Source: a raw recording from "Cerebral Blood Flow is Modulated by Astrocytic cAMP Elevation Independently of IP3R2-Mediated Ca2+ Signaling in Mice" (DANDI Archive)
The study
Astrocytes wrap the brain's blood vessels. The authors ask whether a rise in astrocyte cAMP changes vessel diameter, and whether this needs calcium release through the IP3 receptor type 2. In test mice, cortical astrocytes carry bPAC, a bacterial enzyme that makes cAMP under blue light.

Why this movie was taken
It is one of many recordings and belongs to the control group for the bPAC mice. A female C57BL/6J mouse, about 10 weeks old, under ketamine-xylazine, was filmed from above the somatosensory cortex with a one-photon macroscope. Albumin-mScarlet labels plasma, so surface vessels are bright. Left: fluorescence. Right: smoothed change from the first 18 s, from -5% (black) to +5% (white), mid-grey for none. Bright lines along both walls mean widening, dark lines narrowing; one of each means movement. A 25 ms blue pulse is expected at about 19 s, but its time is not stored in the file. The clip runs 0 to 119.2 s, 0.8 s per frame, each averaging four raw frames; it is an excerpt of a longer recording. Small shifts were corrected and broad brightness changes divided out. Slow, even vessel brightening can come from background bleaching. Scale is not recorded.

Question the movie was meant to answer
In a control mouse, do the surface vessels change in width or brightness around and after the blue-light pulse?

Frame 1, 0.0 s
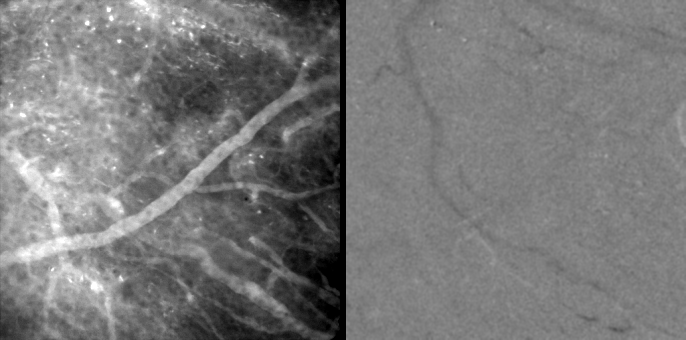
This is the surface circulation of the mouse somatosensory cortex, where pial vessels feed and drain the tissue beneath. Albumin-mScarlet travels in the plasma and fills the lumens, so a broad trunk with side branches stands out against haze from smaller and deeper vessels. The label does not separate arteries from veins. In arteries and arterioles, smooth muscle sets the diameter and so the blood flow; veins have little muscle and change more passively. Astrocyte endfeet, unlabelled here, wrap vessels within the cortex and can release signals that act on that muscle.

In test mice, blue light makes bPAC raise astrocyte cAMP. This control animal should lack that switch, so the pulse expected near 19 s tests whether light alone, or spontaneous vessel activity under ketamine-xylazine, alters the vessels.

The circulation is now in its pre-pulse state. The trunk shows no paired wall lines, and its width is within about 0.5% of its baseline average. Blood content is less even elsewhere: a winding vessel that crosses the trunk is about 0.4% darker than its 18 s mean, without lines that would mark a change in calibre. A smaller plasma share, with red cells filling more of the lumen, would do this, and so would a slow brightness drift. Whether this vessel is an artery or a vein cannot be told yet.

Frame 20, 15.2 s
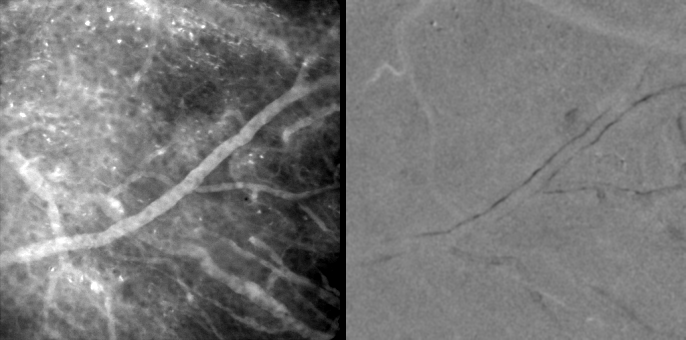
The trunk and its side branch have narrowed together before the expected pulse. At 12.8 s faint bright lines along the trunk's walls marked a widening of about 1.7%; dark lines replaced them from 14.4 s, and at 15.2 s the trunk is about 2.9% and the branch about 3.3% narrower than baseline. One wall is darker than the other, but the trunk's midline has hardly moved, so this is a loss of calibre rather than sideways movement.

Such a fast reversal, shared by parent and branch, suggests an artery whose smooth muscle is contracting, probably as spontaneous vasomotion or after a shift in blood pressure or breathing under anaesthesia. If the pulse came on time, light did not cause it. Whether it lasts is still open.

The winding vessel has gone from darker to slightly brighter than its mean. It brightened across its width at 14.4 s and has mostly faded to faint streaks by 15.2 s, while a thin, kinked side branch that joins it stays bright. That fits plasma-rich blood passing through better than a change in calibre.

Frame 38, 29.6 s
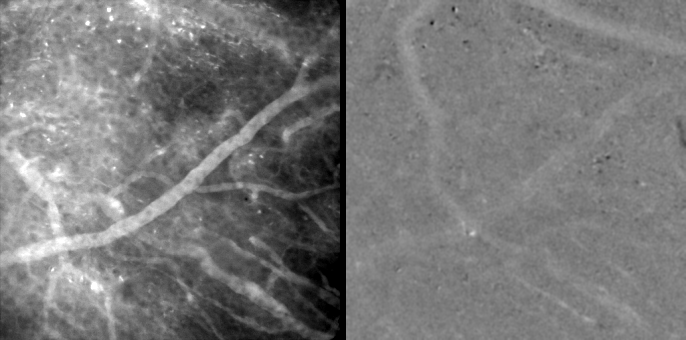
The trunk's narrowing did not last. It was nearly undone by 16.8 s, and at 17.6 s, before the expected pulse, the trunk was already about 1% wider than baseline. From 20.0 to 25.6 s bright lines paired along the trunk and its branch; the trunk stayed about 2-2.5% wide and the branch peaked near 3.8%. By 27.2 s the trunk was back near its starting width, where it remains at 29.6 s.

Because the widening began before 19 s, the pulse is unlikely to have started it, although it could have added to it: strong enough blue light relaxes arteriolar muscle in mice without any opsin (PMC5290324). No lasting response follows. Smooth muscle relaxing and regaining tone in spontaneous vasomotion is the likeliest cause; in awake mice pial arterioles swing at about 0.04-0.13 Hz while venules barely change (PMC12096159). Regular breaths, about 160 a minute under this anaesthetic (PMC7317444), would average out within a frame, but a slower pressure change could contribute.

The winding vessel brightens without wall lines, from about 0.2% at 24.8 s to 0.9% at 28.8 s. That is too quick for background bleaching and fits a larger plasma share as red cells thin out. Bleaching may account for part of the rise in the broad vessel at the field's edge.

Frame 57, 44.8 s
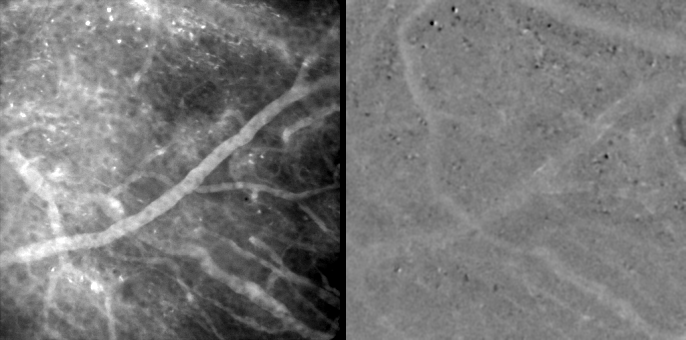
The trunk and its branch go through a second brief narrowing and a shorter rebound. Dark lines first appear in patches along the trunk's walls at 32.0 s; at 33.6 s the trunk is about 3.6% and the branch about 3.8% narrow, and by 36.8 s both are back at baseline. At 37.6 s they are briefly wide, the trunk by about 1.8%, which is gone by 39.2 s; at 42.4-44.8 s only a weak widening, about 0.7% in the trunk, is present. The dip resembles the one at 15.2 s, before the expected pulse, which favours recurring spontaneous vasomotion over a delayed light response. The two troughs are about 18 s apart, slower than a 0.1 Hz rhythm. A blood-pressure disturbance is possible, but fine detail across the field stays equally sharp, so a focus shift does not explain it.

The winding vessel now behaves like a vein. It brightens at 32.0 s; by 34.4 s its main inflow dims while a side branch stays bright, and at 36.0-36.8 s thin bright streams from side branches run along its two margins around a darker core. Streams that stay side by side are expected where tributaries join a larger channel, so changing plasma and red-cell content in each inflow explains this better than calibre or bleaching. By 44.8 s signal has returned along most of its course.

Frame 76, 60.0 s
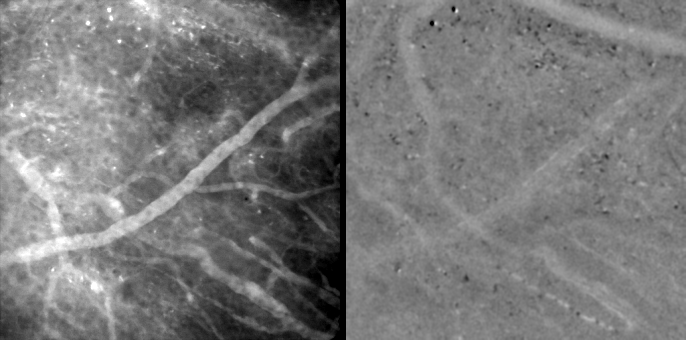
The trunk and its branch widen twice and settle each time. At 47.2 s bright lines run along the trunk, stronger on one wall although its midline hardly moves; they weaken at 48.8 s, return at 50.4 s, when the trunk is about 1.9% wide, and are gone by 52.8 s. At 57.6 s both walls are clearly bright and the branch joins in, the trunk about 2.9% wide, but by 60.0 s only a faint, even brightening remains. These peaks are about 7 s apart, much closer than the two dips, so the rhythm is irregular. The second swing fades within 2.4 s; vasomotion is likely, and a brief pressure change may contribute. No sustained light response is visible.

Blood has stopped in a thin vessel running beside the wider vein beyond the trunk. Until 52.8 s its signal changed from frame to frame as cells passed; from 53.6 s it freezes into a row of beads that only creep until 60.0 s. The beads are probably plasma trapped between stationary blood cells, a transient stall of the kind also seen in cortical capillaries of healthy mice (PMC12340613). The wider vein keeps changing: it brightens strongly at 55.2-56.0 s and fades by 57.6 s, fitting a plasma-rich stretch passing through.

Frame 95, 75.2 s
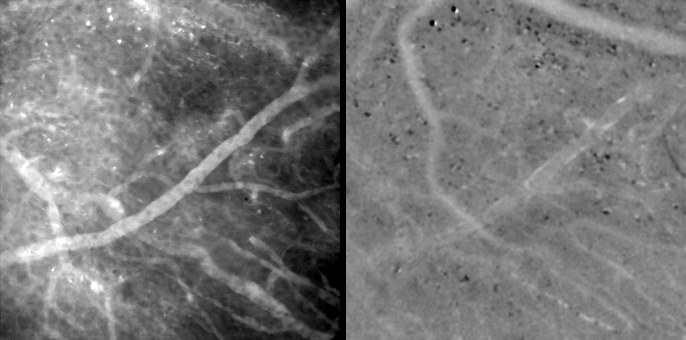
The trunk and its branch narrow for a third time, longer than before, then recover. Dark lines appear along parts of the trunk's walls at 62.4 s, pair along much of its length and reach the branch by 64.8 s, when the trunk is about 3.8% and the branch about 3.1% narrow. They weaken by 67.2 s and are nearly gone by 70.4 s, so the dip lasts about 8 s. The trunk's core stays slightly bright, so lost plasma signal does not explain it. Neighbouring vessels show no matching narrowing, which favours an artery-specific change, probably muscle tone, over a whole-field focus shift. The dip comes about 30 s after the second, so the vasomotion is irregular, with no sign of a sustained light response. At 74.4-75.2 s the trunk widens by about 1%, in patches.

The winding vein and the wider vein beyond the trunk both brighten around 64.8 s. At 74.4 s the vessel beyond the trunk is bright; by 75.2 s it has dimmed while the winding vein is bright up to the crossing. A plasma-rich stretch has probably moved on, which suggests that the two are one channel, with blood passing beneath or over the trunk into the winding course. In the thin vessel the beads are still frozen, so its stall has lasted more than 20 s.

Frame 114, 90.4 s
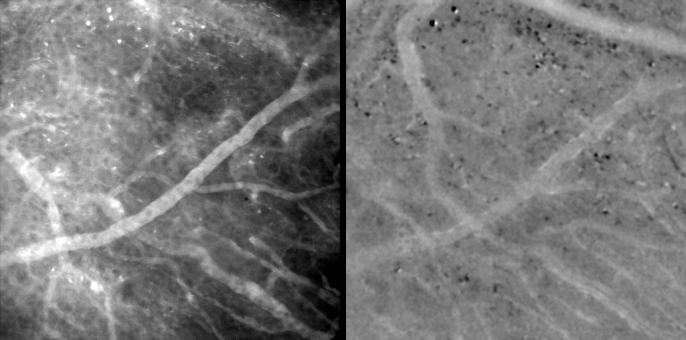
The trunk and its branch widen again, then largely settle. The patchy widening at 75.2 s has faded by 77.6 s, and the walls stay quiet until 84.8 s, if anything slightly narrow. At 85.6 s bright lines appear abruptly along both trunk walls; by 86.4-88.0 s the trunk is about 2.2% and the branch about 3.3% wide, and by 90.4 s only patchy traces remain. The trunk's smooth muscle probably relaxed briefly and regained tone, with a pressure change possibly helping. This recurrent, irregular swing more than a minute after the expected pulse argues against a sustained light response. The trunk's even brightening reflects plasma signal or background, not width.

Blood restarts in the stalled thin vessel: its beads, fixed since 53.6 s, are still there at 84.8 s and gone at 85.6 s, ending a stall of about 32 s. Flow returns in the same frame as the trunk widens, so a rise in perfusion pressure could drive both, but a single coincidence cannot show it.

A thin, looping vessel beside the winding vein lights up at 82.4-84.0 s and is gone by 85.6 s, probably as a plasma-rich stretch with few red cells passed through. The wider vein beyond the trunk is brightest at 81.6 s, fills again at 86.4-88.0 s and dims by 90.4 s, again fitting shifting plasma and red-cell content.

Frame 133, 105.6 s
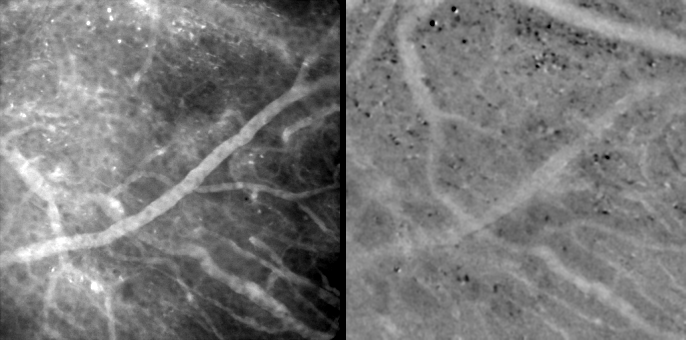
The trunk narrows briefly again, without settling at a new calibre. A faint dark line along part of its walls at 92.8-93.6 s, a narrowing of little more than 1%, is gone by 95.2 s. At 97.6 s it is slightly wide in places, by under 1%, and the branch by about 1.5%. The clearest change comes at 103.2 s: dark lines pair along much of the trunk, now about 2.4% narrow, with patchy traces in the branch, while the core stays bright. By 105.6 s they have gone, so this is a calibre swing rather than lost plasma signal. Clear dips now fall near 15, 34, 65 and 103 s, too irregular for a single rhythm. Spontaneous vasomotion remains likely. Recovery within about 2 s is quick for relaxing smooth muscle, since pial arterioles made to contract by light took up to 30 s to relax (PMC9481242), so a passing pressure change may contribute. Nothing indicates a sustained light response.

The probable vein beyond the trunk dims at 97.6-99.2 s, then fills most brightly at 105.6 s, across its width and without wall lines. Its plasma share probably rose as red cells thinned out.

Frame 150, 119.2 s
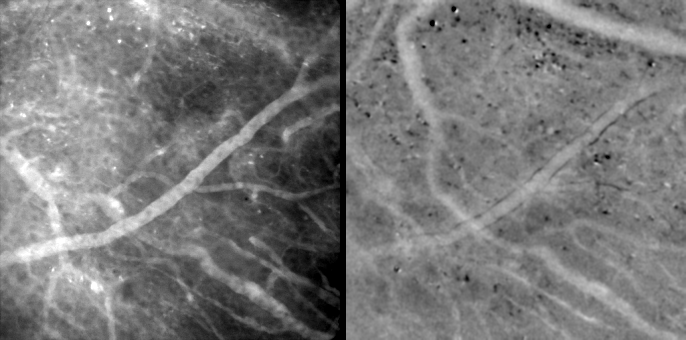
The trunk and its branch narrow again just before the clip ends. The trunk's walls stay largely quiet from 109 to 116.0 s. Thin dark lines then appear along parts of both walls at 116.8 s, and by 117.6 s they pair along most of its length and reach the branch. The narrowing is deepest at 118.4 s, about 3.9% in the trunk and 3.6% in the branch, and only slightly less at 119.2 s. The core stays bright and neighbouring vessels lack matching lines, so this is a local loss of calibre rather than lost plasma signal or whole-field defocus. It takes about 2.4 s to develop, much like the earlier dips; contracting smooth muscle could do this, but so could a fall in pressure, and recovery is not shown.

The trough comes about 15 s after the last, continuing the irregular, probably spontaneous vasomotion seen before the expected pulse. Across the clip, this control shows no sustained width change attributable to light, though one short recording cannot exclude a small effect.

The probable vein beyond the trunk dims at 109.6 s, refills by 114.4-115.2 s and is brightest at 118.4 s, again fitting varying plasma and red-cell content. The slower, even brightening of several vessels could be background bleaching.

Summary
Pial vessels feed and drain the cortex, and smooth muscle sets arterial calibre. Albumin-mScarlet fills the plasma, so wall lines report calibre, while brightening across a whole vessel mostly reports plasma content or background.

The trunk and its branch, probably an artery although the label cannot prove it, swing together around baseline, the trunk by about -4 to +3%. They narrow at about 15, 34, 65, 103 and 118 s, and widen at about 20-26, 50, 58 and 86-88 s, with a briefer widening at 37.6 s. Each completed swing reverses within about 9 s. The first narrowing and the start of the first long widening precede 19 s, so spontaneous vasomotion is the likeliest cause, with blood-pressure changes possibly contributing.

The winding vessel and the wider vessel beyond the trunk are probably one vein. Side branches send bright streams along its margins at 36.0-36.8 s, as converging tributaries would, and its rapid brightness changes appear beyond the trunk up to about 1 s before they reach the far winding course. Shifting plasma and red-cell content explains these; background bleaching could explain the slow rise.

A thin vessel beside the vein stops flowing at about 53.6 s and restarts at 85.6 s.

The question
Partly answered. The vessels do change in width and brightness, but nothing ties a change to the pulse. Narrowing at 15.2 s and widening from 17.6 s come before its expected time. The widening at 20.0-26.4 s is the longest of the clip but is gone by 27.2 s, and swings of similar size recur at 57.6 and 85.6-89.6 s. At 119.2 s the trunk is narrow, as it was before 19 s, so no sustained width change follows. Gradual brightening of several vessels has no clear step at 19 s and may be bleaching. Three other control recordings show no consistent width step at that time. Blue light alone can dilate arterioles if strong enough (PMC5290324), so a small or brief response hidden by spontaneous swings or the unrecorded pulse time cannot be excluded. One control cannot test cAMP or the IP3 receptor.

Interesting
1. The trunk and branch change calibre almost in step, 15-38 s between clear dips, while neighbouring vessels keep their width and fine detail stays sharp. Shared muscle tone or a systemic pressure change could drive this. I am confident of the swings, less of the cause. Diameter measured alongside breathing, blood pressure and focal depth, then after blocking smooth-muscle calcium entry, would separate them.

2. A thin vessel holds a nearly fixed row of beads for about 32 s, probably plasma between stationary blood cells. It restarts in the frame when the trunk widens at 85.6 s, but its stop coincides with no clear trunk change. Confidence is high that the pattern froze, moderate that this is a stall. Labelled red cells, leukocytes and platelets with fast line scans would show what blocked it and whether arterial dilation frees it.

3. Small dark spots in the change map mostly sit on bright puncta and deepen steadily from the start, by about 3% over the clip, without a step at 19 s. Immobile label that bleaches, while plasma is renewed by flow, would do this and would make vessels look relatively brighter. Some puncta could be perivascular or meningeal macrophages that took up albumin. Confidence is moderate for bleaching, low for identity. CD206 labelling and varying the excitation light would help.

